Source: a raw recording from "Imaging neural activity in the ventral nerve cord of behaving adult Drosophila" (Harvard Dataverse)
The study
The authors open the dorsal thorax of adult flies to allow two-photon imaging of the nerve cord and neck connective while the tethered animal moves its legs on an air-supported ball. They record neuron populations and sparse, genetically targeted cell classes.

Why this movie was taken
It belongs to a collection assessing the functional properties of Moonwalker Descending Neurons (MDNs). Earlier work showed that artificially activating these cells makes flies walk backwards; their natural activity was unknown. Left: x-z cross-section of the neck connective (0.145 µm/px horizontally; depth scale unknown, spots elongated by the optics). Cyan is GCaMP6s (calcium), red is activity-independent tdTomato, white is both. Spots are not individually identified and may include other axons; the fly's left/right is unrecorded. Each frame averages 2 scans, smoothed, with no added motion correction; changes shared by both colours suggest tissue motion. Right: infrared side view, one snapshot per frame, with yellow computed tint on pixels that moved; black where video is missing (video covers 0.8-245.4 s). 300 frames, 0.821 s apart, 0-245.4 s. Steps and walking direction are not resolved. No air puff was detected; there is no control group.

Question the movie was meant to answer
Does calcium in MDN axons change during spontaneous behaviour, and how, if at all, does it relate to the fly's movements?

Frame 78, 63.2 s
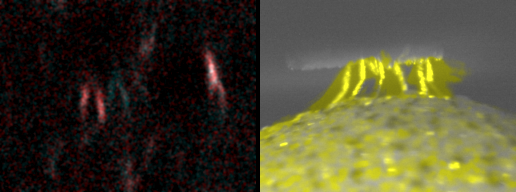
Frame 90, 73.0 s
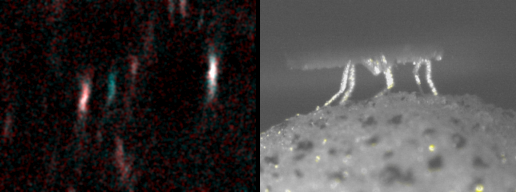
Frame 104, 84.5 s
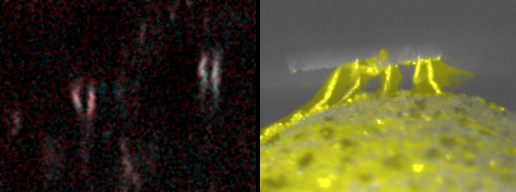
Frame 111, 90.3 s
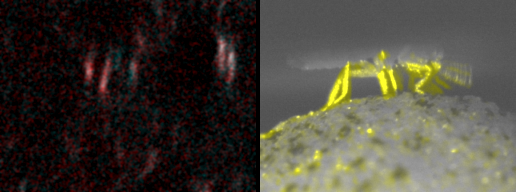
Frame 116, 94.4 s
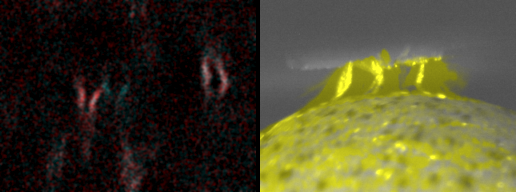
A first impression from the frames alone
MDN calcium rises on both sides while the fly stands almost still, seconds before a vigorous bout. Seen: the ball stays put from 73.0 to 80.4 s. From about 76 s GCaMP6s gains on tdTomato in both main profiles and peaks near 78.8 s. Vigorous movement follows between 80.4 and 82.9 s. The profiles are single, and the dim GCaMP6s profile does not brighten with them, so tissue jumps and a general signal gain explain it poorly. Known: forced MDN firing drives backward walking. Inference: spontaneous MDN activity may occur without walking, as preparation, a subthreshold command, arousal or a small leg adjustment. A middle leg does shift slightly around then. The onsets at 94.4 and 191.2 s lack a clear earlier rise, so this is not a general start signal.

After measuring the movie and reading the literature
Backward-walking neurons often active in motionless flies
In most periods when two flies stood still (strongly in only one of them), calcium in axons labelled as backward-walking command neurons was higher than during movement, and it did not build up in the last seconds before the next movement.

Moonwalker Descending Neurons (MDNs) make flies walk backward when forced to fire. Does their calcium rise in a fly standing almost still, and does that herald the next bout?

Three tests a strong claim needs are missing or negative. Walking direction before stops cannot be read from these snapshots; the axons are not individually identified; and the main movie alone shows no significant link between calcium and stillness (p=0.19).

The event itself is real. While the fly stood (73-80.4 s), GCaMP6s rose about 27% in the left profile and 17% in the right, with flat tdTomato and a falling third profile; unclipped pixels show it. But the ball was not fixed: it crept about 4.8 px, mostly before 77 s, and a middle leg shifted. The creep is backward if the fly faces right, an inference. The rise is modest: a fifth of equally long windows match it.

The pre-bout framing fails: 0 of 11 movement starts after at least five still frames, in three movies, show a final rise.

What repeats is higher calcium in stillness: 11 of 13 still periods across four movies are clearly above the moving level, two are at baseline. Strong, more than two-fold elevation is in 6 of 13, all fly 1. There the lateral axons turn from red to cyan, while the central profile in the same sections stays within ±0.1 log units in all nine periods. Large events keep climbing about 4 s after the stop. Fly 2 shows only mild elevation, two of its short periods are decaying from earlier peaks, and its highest peaks occur during movement.

The pattern around stopping is mixed: a clear rise in 7 of 12 stops, flat in 3 including this event, falling in 2. One still period with similar ball creep has baseline calcium, so neither stillness nor creep is sufficient.

Could imaging produce it? Sharper profiles in stillness do not explain it: equally sharp moving frames keep a low ratio in all four movies. Averaging and smoothing treat both colours alike and only blur timing to about a second.

The source paper reports correlated MDN activity before backward rotations, with no standing-still analysis in passages I read. The nearest result is rest-encoding descending neurons of unstated MDN identity. Larval MDNs halt forward locomotion through Pair1, a possible mechanism, untested here.

Conclusion: a genuine event, wrongly framed as pre-bout. What remains is a lead, strong in one of two flies: putative MDN axons are often active while the fly holds still. Backward steps just before stopping, or a slight backward push, remain live alternatives.

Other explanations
1. Preparation for the next bout: about 5%. For: order of events in the main movie. Against: 0 of 11 movement starts after ≥5 still frames show a rise over the last seconds (changes 0.00 to -0.39). The main bout's first net ball displacement is about 30 px toward the rear, i.e. not backward, but the match is only 0.52.
2. A backward command expressed as a tiny push or tonic posture: about 25%. For: ball creep in the presumed backward direction before and during the rise, plus a middle-leg shift. Against: comparable creep in 1315 frames 201-209 with baseline calcium; high calcium outlasts creep.
3. Slow indicator decay after backward steps just before stopping: about 15-20% as contributor. For: some rises start before the stop; two fly 2 periods (main 50-52, other3 12-14) are simply decaying; direction unreadable. Against: fly 1 calcium climbs about 4 s into stillness; the main rise starts about 4 s after near-stop.
4. Focus, tissue motion or clipping: under 5%. For: profiles are sharper when still. Against: in moving frames as sharp as still ones, ratio stays low (1310: 0.06 vs 1.00 still; 1315: 0.10 vs 0.73; other3 0.02 vs 0.44; main 0.07 vs 0.21), and sharpness does not predict ratio while moving (r -0.17 to 0.03); red and central profile nearly flat.
5. Non-MDN axons labelled by the line: about 10%; cannot be excluded.

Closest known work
Nearest: PMC9605690 (opened, passages): population imaging in which a very small fraction of descending neurons encode resting, proposed to suppress other behaviours or drive postural tone. Same kind of signal; not identified as MDNs in the passages read. What is left as new: that putative MDN axons may be among the rest-active cells, in one of two flies strongly.
PMC6197219 (source, opened): same dataset; bilateral MDN events before backward rotation; no standing-still analysis in passages read.
PMC7710706 (opened, passages): cites a sustained MDN calcium response during backward walking bouts (its ref. 41, not opened); sustained signal is the same, stillness differs.
PMC6097840 (opened, passages): larval MDNs drive backward locomotion and halt forward locomotion via Pair1; a mechanism, not MDN activity in standing adults.
PMC13001486 (opened, passages): Inx8-knockdown flies pause instead of walking backward on MDN activation; a manipulation.
PMC11446846 (opened, passages): halt neurons; MDN treated as backward-walking neuron.
PMC8298091 (title and abstract only): adult MDN-Pair1 circuit persists.

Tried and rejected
Pre-movement build-up: 0 of 11 starts. Focus/sharpness: sharpness-matched moving frames stay low in all four movies. Clipping: does not create the rise. Frame averaging and smoothing: act on both colours alike and on the flat central profile, so do not explain a lateral GCaMP-only change; they limit timing to about 1 s. Ball creep as sufficient cause: not supported. A uniform rise at the moment of stopping: not supported, 7 of 12. Within movement far from stills, calcium falls weakly with leg motion in fly 2 (r -0.26, -0.31), not in fly 1 (-0.09, 0.03). Pre-stop walking direction: tried, unreadable.

